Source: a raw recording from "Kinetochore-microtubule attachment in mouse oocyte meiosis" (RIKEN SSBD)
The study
The authors ask how the stability of kinetochore-microtubule attachments is regulated in space and time during meiosis I in mouse oocytes, and examine the roles of Aurora B/C kinase, phosphatase recruitment to kinetochores and bivalent stretching.

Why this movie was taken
It is one of a set of live recordings made to follow kinetochores and chromosomes in oocytes with or without Aurora B/C inhibition. The archive says the inhibitor AZD1152 was added 3 h after nuclear envelope breakdown, but the frame of addition is not recorded, it may not fall within this file, and this oocyte could be an untreated control. It is one of two recordings in its session, probably consecutive parts. Left: confocal fluorescence, maximum projection of 17 planes 1.5 µm apart; green mEGFP-CENP-C (kinetochores), magenta H2B-mCherry (chromosomes). Right: transmitted light, middle plane only. 43 frames about 5.07 min apart, 0 to 212.7 min from the start of the file; meiotic stage at the first frame not recorded. Field 30 µm, 0.119 µm per pixel. Projection hides depth; microtubules are not labelled. Images are smoothed, gamma 0.8, with fixed contrast per channel; bleaching is uncorrected. Whole-field jumps are probably microscope re-centring.

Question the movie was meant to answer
How do the arrangement and positions of chromosomes and their kinetochores change over time in this oocyte, if at all?

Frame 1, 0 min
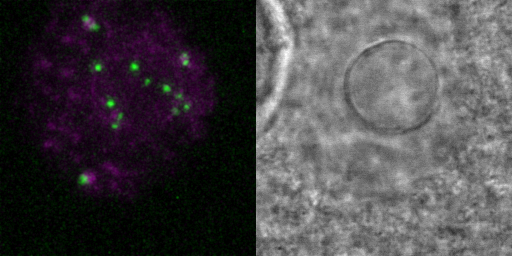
This is a mouse oocyte whose nucleus, the germinal vesicle, still appears intact, so meiosis I has probably not yet resumed. H2B-mCherry fills a rounded nuclear territory about 22 µm across as a diffuse haze with faint patches, meaning chromatin is not yet condensed into discrete bivalents. The smooth sphere about 11 µm wide in transmitted light is the nucleolus, surrounded by smoother nucleoplasm and then granular cytoplasm.

Mouse oocytes carry 20 bivalents, each a pair of homologous chromosomes held by chiasmata. CENP-C marks only about 14 resolvable foci, some paired and several with brighter H2B, which fits centromeres clustered in chromocentres, though projection may merge others. Many foci overlie the nucleolus or its rim, while a few lie far out, probably near the envelope.

In other work, envelope breakdown lets microtubules reach the chromosomes; a bipolar spindle forms, and homologous kinetochores are pulled towards opposite poles, stretching the bivalents. Aurora B/C destabilises attachments, while phosphatases recruited to kinetochores help stabilise them. The experiment asks how that balance is set. Since AZD1152 was scheduled 3 h after breakdown, any inhibition should lie ahead, so this is a starting state before attachment.

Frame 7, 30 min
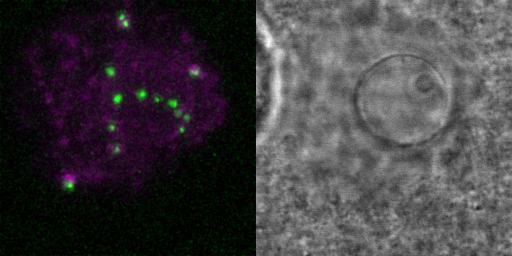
The oocyte is still in the germinal vesicle state: its single nucleolus remains round and about 11 µm wide, H2B-mCherry still fills the nucleus diffusely, and no discrete bivalents have condensed. Kinetochores therefore probably remain out of reach of spindle microtubules.

The chromatin moves nonetheless. Relative to the nucleolus, the outlying CENP-C foci on opposite sides of the nucleus and several on its left flank turn gradually in the same sense, the outermost by roughly 15°, while their order around the nucleolus is largely kept. The outlying focus nearest the right edge hardly turns, so rigid rotation is not the whole explanation. Slow nuclear turning plus local chromatin drift probably account for it; in other work, cytoplasmic actin and microtubule activity agitates this nucleus. Foci separate and merge between frames, probably through jiggling and projection, not bivalent stretching.

A roughly 2.5 µm round inclusion becomes clear inside the nucleolus, probably a nucleolar vacuole, but a single focal plane cannot show whether it formed now.

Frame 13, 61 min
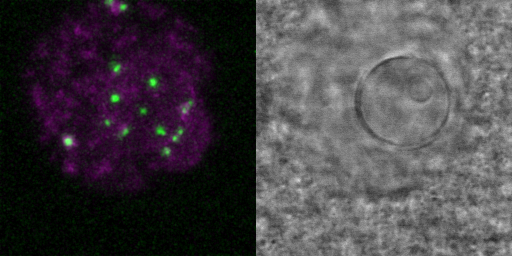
The oocyte is still held in the germinal vesicle state at 61 min: the nucleolus stays round and about 11 µm wide, and H2B-mCherry remains a patchy nuclear haze without discrete bivalents. Spindle attachment has therefore probably not begun, and no effect on it can be judged yet.

The nucleus is mechanically restless. Its outline changes from tapered to rounder, with a notch and lobe beside the nucleolus in the last frame. The largest rearrangement falls in the final 5 min: the outlying kinetochore clusters on the left and right shift in a clockwise sense relative to the nucleolus, the right one by about 3.5 µm, while the upper pair moves outward instead. Cytoskeletal forces probably both turn and deform the nucleus, though tilt in depth could contribute.

That upper CENP-C pair widens from roughly 0.9 to 1.5 µm by 35 min, then reorients around shared H2B; centromeres rearranging in one chromocentre explain this better than bivalent stretching. The nucleolar inclusion persists without clear net movement.

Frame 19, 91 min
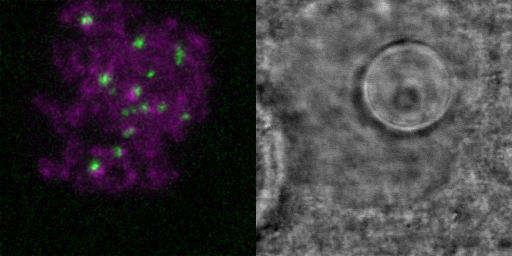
The oocyte is still in the germinal vesicle state, because the nucleolus persists as a round body about 10–11 µm across, but its chromatin is reorganising. From about 81 min H2B-mCherry loses its even haze, and by 91 min it forms coarser patches with dark gaps and a lobed outline, most clearly left of the nucleolus. This could be early condensation, though a folding nuclear envelope would look similar. No discrete bivalents are visible, and smooth nucleoplasm still meets granular cytoplasm below, so breakdown is not evident.

The outlying CENP-C clusters above and at the lower left both end about 30° counterclockwise around the nucleolus, against the shift seen just before 61 min. They move unevenly: the lower one turns early, the upper mostly after 76 min. The nucleolar inclusion, previously stationary, shifts from upper right to below centre. Back-and-forth cytoskeletal agitation, with some tumbling in depth, fits better than directed kinetochore transport. Foci split and merge without sustained stretching.

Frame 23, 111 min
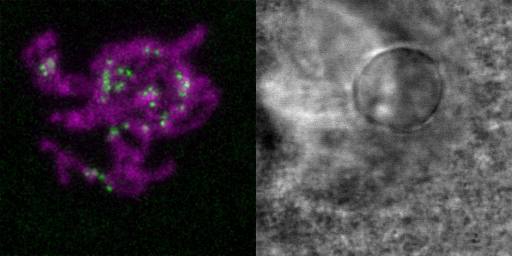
The oocyte is leaving germinal vesicle arrest as its chromatin condenses, which supports condensation over envelope folding as the cause of the coarsening at 91 min. The change is progressive: H2B-mCherry already projects as separate strands on the left of the nucleus by 96 to 101 min, and by 111 min it forms thick, bright strands separated by dark gaps, many wrapped around the nucleolus. Individual bivalents still cannot be counted.

CENP-C resolves from about 20 foci at 91 to 101 min into about 24 at 106 min and 31 at 111 min, many of them along the nucleolar rim. The lower-left cluster becomes a row just over 3 µm long. Clustered centromeres are probably separating as chromosomes individualise; spindle-driven bivalent stretching is a less likely explanation this early.

The envelope has not clearly failed. The sharp border below the nucleolus fades from 101 min and granular cytoplasm comes to lie nearer to it, but the granules stop at the edge of the chromatin territory, which has drawn in with them, and a focus shift could contribute. The nucleolus persists at about 10 µm, and CENP-C remains confined to kinetochores, with almost none on chromosome arms. If breakdown follows soon, AZD1152 addition 3 h later would fall after this file ends.

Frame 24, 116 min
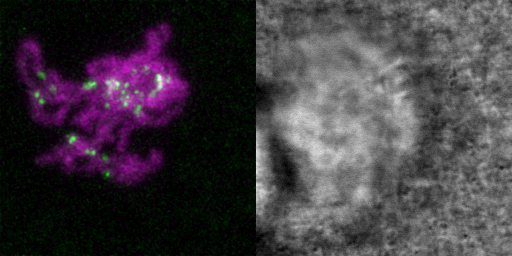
The nucleolus disassembles within this 5-minute step, which makes nuclear envelope breakdown at about this time likely. Its sharp rim is gone in transmitted light. A focus change could hide it from one plane, but the projected kinetochores agree: the CENP-C foci that ringed it across roughly 9–10 µm now fill a compact group about 7 by 5.5 µm. Chromatin probably collapses inward once the body it wrapped dissolves; nothing here requires microtubule pulling.

CENP-C also begins to appear faintly along chromosome arms, where its signal was close to background at 111 min, while H2B-mCherry there brightens only modestly. Cytoplasmic CENP-C probably now reaches the chromatin through an opening envelope, although a change in its binding on entry into M phase could do the same.

H2B-mCherry forms narrower, looping strands, so condensation continues, though single bivalents still cannot be counted. The upper-left centromere cluster opens into several foci over about 3 µm, and the lower-left row appears longer, fitting continued declustering rather than bivalent stretching.

A smooth zone still borders granular cytoplasm, so organelles have not invaded. Breakdown near now would put AZD1152 addition at about 290 min, beyond this file.

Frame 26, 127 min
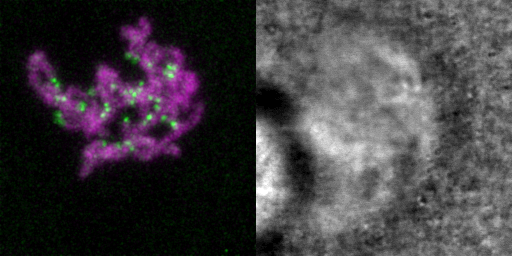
CENP-C loads onto the chromosomes while they individualise within the former nuclear territory, without yet being gathered into a spindle. Its signal along the chromosome arms roughly doubles by 122 min and peaks near 127 min, and the total kinetochore signal rises about 1.7-fold from 116 min, while H2B-mCherry hardly changes. This probably reflects cytoplasmic CENP-C gaining access to chromatin and strengthens the case for envelope breakdown near 116 min, though altered binding in M phase could contribute.

H2B-mCherry, broad and looping at 116 min, breaks by 127 min into shorter, thicker segments with clear gaps. The whole set still spans about 20 µm, so condensation is outpacing any collective movement.

Kinetochores separate along with the chromosomes, from about 27 resolved foci to 37. The compact central CENP-C group opens out again to about 8 by 8 µm, so the inward collapse at 116 min was local and brief, and a bar-like cluster on its right resolves into a tight knot of several foci. The lower row swings from oblique to nearly horizontal as its chromatin moves closer to the main mass. Neighbouring foci share no common axis, so declustering explains the spread better than bipolar stretching; early microtubule or actin forces could contribute.

Granular cytoplasm still stays outside a smooth zone, so organelle invasion lags behind probable envelope breakdown.

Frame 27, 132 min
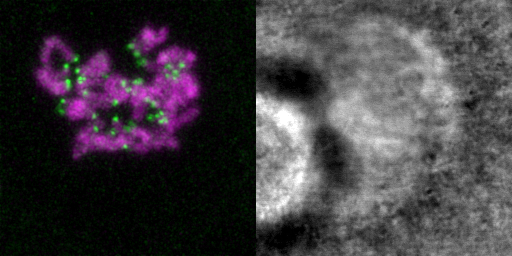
The chromosomes begin to draw together while they keep shortening. The H2B-mCherry set shrinks from about 20 by 19 µm to about 19 by 16 µm: the upper arm thickens into a blob and the lower bar comes closer to the main mass, so collective gathering now accompanies condensation. The set also appears to turn clockwise by roughly 9°, so part of the change in outline may be rotation.

Kinetochores increasingly face inward. CENP-C foci at the left and upper edges sit on the inner sides of their chromosomes, leaving the arms outside, and the row lying along the lower bar at 127 min has scattered, with most foci now on its inner side. The upper-right knot opens to about 2 µm. In other oocytes, microtubules first assemble into an apolar spherical spindle (PMC12457643); early kinetochore contacts with such a mass are probable here, though actin or continued condensation could contribute. Foci share no common axis, so bipolar stretching is not evident.

The smooth zone persists, but its right border shifts about 3 µm relative to the chromosomes, suggesting that they move within the cytoplasm, unless focus changed.

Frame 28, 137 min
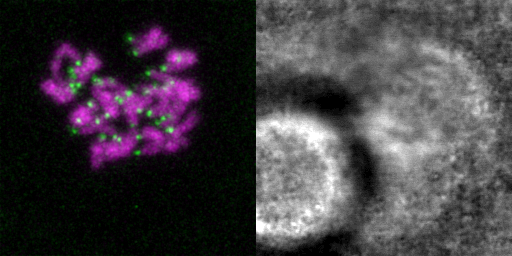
The chromosomes keep individualising, but their collective gathering pauses. H2B-mCherry resolves into more compact bodies: the lower bar splits into two pieces and closes much of its gap with the main mass, while two blobs at the upper edge become isolated. The set still spans about 19 by 17 µm, so the shrinkage at 132 min has not continued.

About 39 CENP-C foci can now be resolved, close to the 40 homologous kinetochores expected of 20 bivalents, so declustering is nearly complete. The tight knot at the upper right has dispersed. Left-side foci sit within a cleft between chromosome arms, and two foci about 1.9 µm apart lie at one end of the isolated upper chromosome, fitting the two telocentric homologues of one bivalent. Others lie on outer edges, and no common axis emerges, so inward facing remains partial and early microtubule contact unproven.

The smooth zone's right border and a refractile sphere about 15 µm wide, probably an oil droplet left by injection, both shift about 3 to 3.5 µm relative to the chromosomes. That favours real displacement between chromosomes and cytoplasm over a focus change, probably cytoskeletal flow or chromosome drift.

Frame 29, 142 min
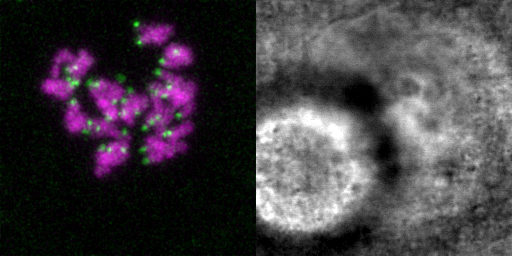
The chromosomes spread into more separate groups instead of gathering, so individualisation still outpaces congression. The H2B-mCherry set remains about 18 by 18 µm, but the lower bar's two pieces part by more than 1 µm and the cleft extends upward, leaving a right-hand group partly separated from the central and left chromosomes. The right half of this break is lined by CENP-C foci, many on the group's inner side, and the left cluster's foci also stay on its inner face. Kinetochore-led contact with a central microtubule array is therefore plausible, but outward-lying foci remain and microtubules are unseen.

The isolated upper chromosome moves outward with both its foci, still at one end, which separate from about 1.9 to 2.2 µm. There is no clear bipolar stretching; the small widening could be tilt.

The refractile sphere advances about 3.5 µm towards the chromosomes while the left cluster barely moves, so cytoplasmic movement probably continues, and the droplet could be deforming the set.

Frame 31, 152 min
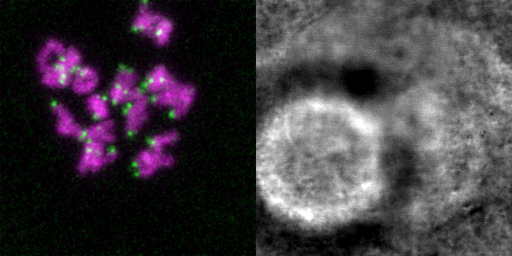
The chromosomes are still scattering rather than congressing, about 36 min after the probable envelope breakdown. H2B-mCherry breaks into more islands: the right-hand group splits into upper and lower parts, with a gap of nearly 2 µm by 152 min. Its uppermost chromosome joins the isolated upper one by 147 min, and together they move outward to the field edge, leaving a gap of about 2.5 µm. Part of the central mass detaches and sits beside the left cluster.

Several islands carry CENP-C on their inward sides, so contact with central microtubules remains possible, but other foci face outward. One newly exposed oval chromosome has a focus near each end, probably a bivalent's homologous kinetochores, about 2.3 µm apart without sustained stretching.

The refractile sphere advances nearly 3 µm across the set while the lower-left chromosomes shift slightly towards it, so that they increasingly overlap in projection instead of being pushed away. They probably lie at different depths, which weakens my 142 min suggestion that the droplet deforms the set. Cytoskeletal flow or early microtubule forces probably spread the groups.

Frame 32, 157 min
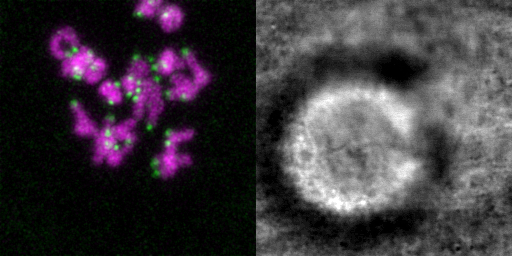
The chromosomes still lack a common spindle axis about 41 min after probable envelope breakdown, and local separation continues. H2B-mCherry opens a gap between the central mass and the right-hand group, which loosens from a solid clump into an open loop, and the small central-left chromosome moves clear of the lower-left group. A ring-like body, probably a bivalent with chiasmata on both arms, stands out at the left cluster's outer end.

CENP-C foci line the lower-right island's inward face with its arms projecting outward, which fits kinetochore-led contact with central microtubules. Elsewhere foci point in mixed directions, without a clear sign of sustained bivalent stretching.

After allowing for a shared shift of the field, the lower chromosomes move about 1 µm rightward relative to the upper ones, while the refractile sphere moves about 2 µm the same way relative to the whole set. Partial dragging or pushing therefore becomes plausible again, although shared cytoplasmic flow would explain it too.

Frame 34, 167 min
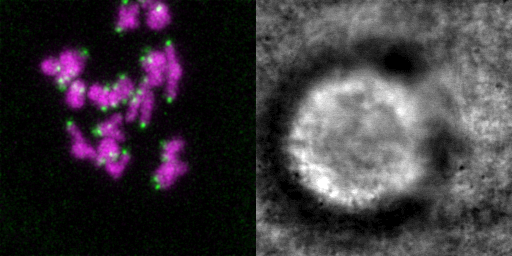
One bivalent may now be coming under opposing forces, about 51 min after probable envelope breakdown. The outer side of the right-hand group, an open loop at 157 min, straightens into a slender chromosome with CENP-C at each end. The spacing between the foci grows steadily from about 5.2 to 6.1 to 6.7 µm, but the length along its chromatin rises only from about 6.3 to 6.8 µm, so most of the change is unbending and little is stretch. Microtubules attached to homologous kinetochores could pull it straight; rotation into the projection plane could give a similar increase. A neighbouring elongated chromosome lies nearly parallel, without clear lengthening, so a local shared axis is emerging.

The rest of the set is not bioriented. An oval chromosome leaves the left cluster, the central-left chromosomes close up into a short row, and the upper pair stays apart. The ring-like body loses its hole by 167 min, probably by turning edge-on.

The refractile sphere shifts about 2 to 3 µm towards the upper chromosomes relative to the set, while the lower-left cluster moves the opposite way, weakening the dragging idea.

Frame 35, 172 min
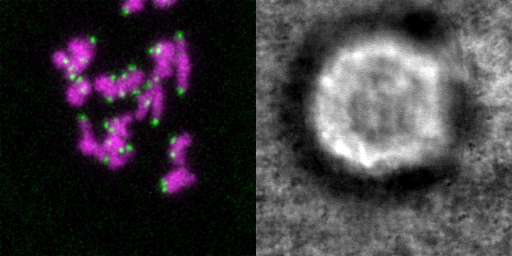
The chromosome set lengthens along the direction the straightened right-hand bivalent already lies in, so a shared axis may be emerging about 56 min after probable envelope breakdown. After allowing for a field shift, the upper pair moves away from the lower-right island by about 2.4 µm, and much of the pair leaves the field.

The slender bivalent stops lengthening: its CENP-C foci stay about 6.7 µm apart. It is now straight, so further gain would need real stretch against its chiasmata, and none is seen; the end of a rotation would look the same. In the central row, CENP-C foci now lie more clearly along two opposite sides, roughly 2.5 µm apart, fitting homologous kinetochores starting to face opposite poles along that same axis. Elsewhere, the foci of the lower-right island both face inward, so biorientation is not general.

The refractile sphere shifts about 3 µm toward the upper right-hand chromosomes without obvious matching displacement of its neighbours, further weakening the idea that it drags them; microtubule forces or independent cytoplasmic flow are likelier.

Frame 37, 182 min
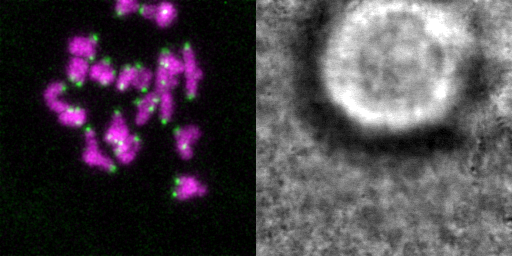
The chromosomes are still dispersing into individual bivalents about 66 min after probable envelope breakdown. The left cluster unpacks into stacked bodies, and a curved chromosome swings outward from it, already emerging at 177 min. The central row splits, and the two lower-right chromosomes separate by about 2 µm. The main set widens by roughly 2.4 µm without clear further lengthening, which weakens the spindle elongation I suggested at 172 min. Loading onto the outer surface of an expanding microtubule array is probable, but unseen; in other mouse oocytes chromosomes travel along the surface of a spherical spindle (PMC12457643).

Opposing tension may be present on a few bivalents only. The slender right-hand one holds about 6.4 µm at 177 min, then shortens slightly to about 6.1 µm, so its stretch is relaxing or it has tilted. A lower-left chromosome, now distinct, carries CENP-C at both ends about 5.4 µm apart, but on a different axis. The lowest chromosome keeps both foci on its inward side, so general biorientation is lacking.

The refractile sphere moves nearly 6 µm relative to the set, about half in each step, without the chromosomes following, so it is not dragging them.

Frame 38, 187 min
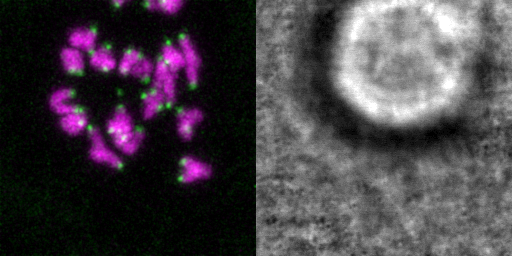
The chromosomes turn together slightly about 71 min after probable envelope breakdown, hinting that a shared structure now links them. Apart from a field shift, the right-hand chromosomes and the left-hand ones move in opposite senses around the set, but the best overall turn is only about 3° counterclockwise. The slender right bivalent and the lower-left one tilt the same way by more, roughly 10° and 6°, so individual bivalents also swing on their own. A common microtubule array slowly rotating is a possible cause, though cytoplasmic flow could also turn the set.

Much of the set surrounds a chromosome-poor space, with many CENP-C foci on its inner edge. In other mouse oocytes, chromosomes form a belt around the early spindle (PMC12457643); this could be a loose version. The curved left chromosome folds into a hook, with its kinetochore end pointing inward, reversing some of its outward swing.

Biorientation has not clearly spread: interfocus spacing is about 6.0 µm on the slender bivalent and 5.8 µm on the lower-left one, changes too small to separate from tilt. The lowest chromosome's foci both still face inward.

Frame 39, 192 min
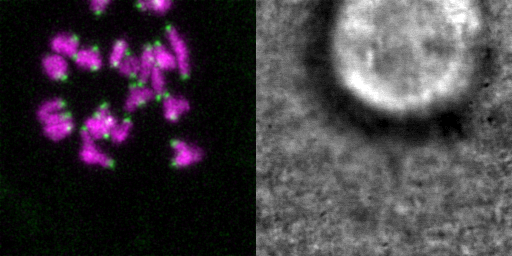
The chromosome set keeps turning in the same sense about 76 min after probable envelope breakdown, and faster, so the slight rotation at 187 min was not a one-frame fluctuation. After allowing for a field shift, right-hand chromosomes move upward and left-hand ones downward, a turn of roughly 5–7° across the set. The slender bivalent tilts about 5° further, but the lower-left one does not, so the set also deforms. A turning microtubule array remains the probable cause, loosely coupled to individual chromosomes; cytoplasmic flow could contribute.

The belt-like arrangement looks clearer on the left: the hooked chromosome packs against its neighbour, and their CENP-C foci line up facing the chromosome-poor space. The lower central chromosomes come up against the lower-left bivalent.

Stretch does not spread. The slender bivalent holds about 6.1 µm, whereas the lower-left one bends and shortens from about 5.8 to 5.4 µm, a change small enough to be tilt, so any opposing tension on it is weak or unsteady. The lowest chromosome's foci both still face inward.

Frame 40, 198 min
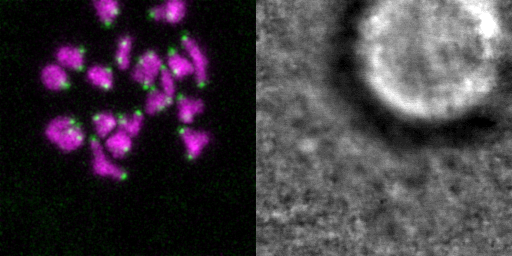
A second bivalent on the right may be turning towards biorientation about 81 min after probable envelope breakdown. The lowest chromosome, whose CENP-C foci had both faced inward, now carries them near opposite ends. Their spacing grows from about 2.4 to 3.2 µm, the latest step in a steady widening from under 1 µm at 172 min, and their line lies almost parallel to the slender bivalent. The chromosome also closes by nearly 2 µm on its upper neighbour. One homologue gaining attachment towards the other pole would explain both changes, though rotation in depth could mimic the widening.

Collective turning slows: the slender bivalent changes tilt by only about 1°, and the marked upward movement on the right is now largely this one chromosome. The lower central clump loosens into distinct bodies, so individualisation continues.

No other bivalent shows lasting stretch. The slender one is about 5.9 µm between foci, while the lower-left one returns from about 5.4 to 5.7 µm, so its earlier shortening was not lasting. Several left-hand chromosomes still keep both foci inward, so biorientation is not general.

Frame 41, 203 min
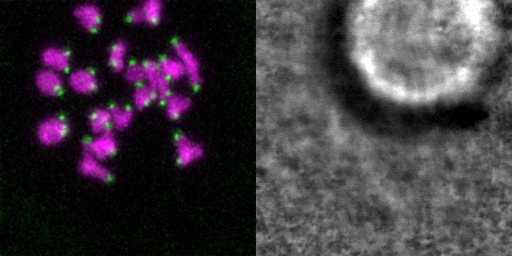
The chromosome set still lacks stable biorientation about 87 min after probable envelope breakdown. The lowest right-hand chromosome, a candidate for turning towards biorientation at 198 min, partly reverts: both CENP-C foci lie on its inner side again with arms outward, their line is no longer parallel to the slender bivalent, and the gap to its upper neighbour reopens by about 1.3 µm. Their spacing falls only from about 3.2 to 2.9 µm, however, so the homologous kinetochores remain farther apart than before 198 min. A fluctuating attachment or a change of tilt fits this better than completed reorientation.

The belt-like arrangement persists. Left-hand chromosomes mostly carry their foci towards the chromosome-poor space, and the lowest of them now does so more clearly. The central clump opens into several elongated bodies, with foci mainly at their upper and lower sides, roughly along the slender bivalent's axis, so local alignment may be growing.

The slender bivalent turns about 5° further counterclockwise at roughly 6 µm, but the lower-left one tilts oppositely, so collective rotation is no longer coherent.

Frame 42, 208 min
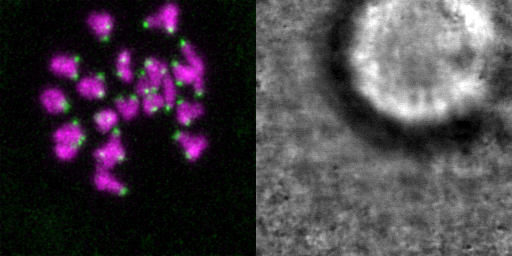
The chromosomes keep shuffling about 92 min after probable envelope breakdown, with no general biorientation. After allowing for a shared field shift, one central chromosome travels nearly 2 µm towards the central clump with both CENP-C foci leading. Kinetochore-led transport along microtubules is the likeliest reading, with both homologues pulled the same way.

The lowest right-hand chromosome closes again on its upper neighbour by about 1.4 µm, reversing its last movement, while both foci still face inward and remain about 2.8 µm apart. This supports fluctuating attachments rather than progressive orientation.

In the clump, one chromosome now stands out as a rod with foci near opposite ends, about 4.4 µm apart and nearly parallel to the slender bivalent, so local alignment there strengthens. The slender bivalent keeps its length, about 6.2 µm, but swings about 7° clockwise, so the earlier counterclockwise turning has not persisted. The lower-left one stays near 5 µm.

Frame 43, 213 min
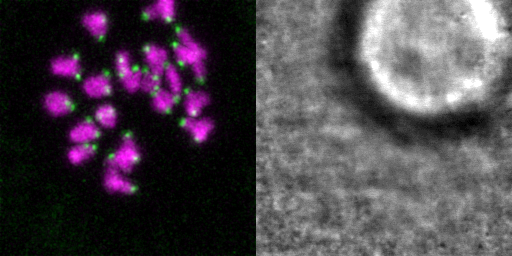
The chromosome set turns together again about 97 min after probable envelope breakdown, so collective rotation is intermittent. Upper chromosomes move left, lower ones right and right-hand ones upward, roughly a 6–7° counterclockwise turn; the slender bivalent and the neighbouring rod tilt the same way and stay nearly parallel. A loosely linking microtubule array is the probable cause.

Individual transport continues within it. The central chromosome travels about 3 µm further, with a CENP-C focus at its leading edge, and joins an upper neighbour, strengthening the case for kinetochore-led movement. The lower-left clump splits into two bivalents, each with both foci facing the chromosome-poor space.

The slender bivalent reaches about 6.7 µm, near its earlier maximum, but the lower-left one stays short at about 4.7 µm. General biorientation is still absent as the file ends, before AZD1152 would be due if breakdown was near 116 min. That is not clearly abnormal this early, because in other mouse oocytes spindle elongation and bivalent stretching come later, during the prometaphase-to-metaphase transition (PMC12457643).

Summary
In mouse oocytes, chromatin condenses into 20 bivalents as the nuclear envelope breaks down; microtubules then form an apolar mass, and as the spindle elongates homologues are stretched towards opposite poles (PMC12457643). This oocyte began in germinal vesicle arrest, with diffuse H2B-mCherry and an intact nucleolus, while its chromatin drifted and turned. H2B coarsened from about 81 min, showed strands by 96 to 101 min and thick ones by 111 min, while CENP-C went from about 20 foci to 31. The nucleolus disappeared by 116 min. CENP-C then appeared on chromosome arms from 116 min, peaking near 127 min, and kinetochore signal nearly doubled from 111 min, so breakdown probably occurred near 116 min. Chromosomes individualised from 127 min, with about 39 of 40 expected kinetochores resolved from 137 min; they drew together only briefly at 132 min, then scattered into islands by 152 min. One slender bivalent straightened between 157 and 167 min, its kinetochores parting from about 5.2 to 6.7 µm with little gain in chromatin length, and later fluctuated. By 187 min many chromosomes loosely surrounded a chromosome-poor space with kinetochores facing inward, probably on an unseen microtubule array. The set turned intermittently and chromosomes kept shuffling until 213 min, without general biorientation.

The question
The movie answers the descriptive question partly. Kinetochores go from clustered in an intact nucleus (0 min), through declustering and condensation (91–137 min), to individual bivalents in scattered islands (152 min) and a loose belt, many with foci inward (187–213 min). No metaphase plate or anaphase appears; two sister oocytes of the same session pass through similar loose belts and show elongated bivalents only later, so this is not clearly abnormal. Projection can mimic changes in stretch or orientation, and some chromosomes leave the field. Attachment stability can only be inferred, because microtubules are unlabelled. The file says nothing about Aurora B/C inhibition: with breakdown near 116 min, AZD1152 would be due near 290 min, after the end, and this oocyte may be an untreated control.

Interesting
First, centromeres start to decluster before the nucleolus visibly disappears, from about 20 foci at 91–101 min to 31 at 111 min, and finish afterwards. CENP-C reaches the arms only from 116 min. Condensation, rather than microtubules, may begin the separation, and envelope opening may admit the extra CENP-C; altered binding in M phase is an alternative. Confidence is moderate. Imaging a nuclear envelope marker with and without nocodazole would test this.

Second, the set turns together by about 5–7° in the steps ending at 192 and 213 min, with little common turning between. A weakly linking microtubule array could explain it. I am fairly sure of the turning in projection, but not of the cause. Labelled microtubules, three-dimensional tracking, and separate microtubule and actin depolymerisation would distinguish array rotation from cytoplasmic flow.

Third, bivalents behave unequally. The slender one stays near 6 to 6.7 µm once straight, while the lowest right-hand one widens from under 1 to 3.2 µm between 172 and 198 min, nearly aligns with it, then turns away and stays near 2.8 µm. Attachment stability may differ between bivalents within one oocyte. Confidence is low to moderate because of tilt. Three-dimensional interkinetochore tracking, chromosome identification and cold-stable microtubule assays would test it.

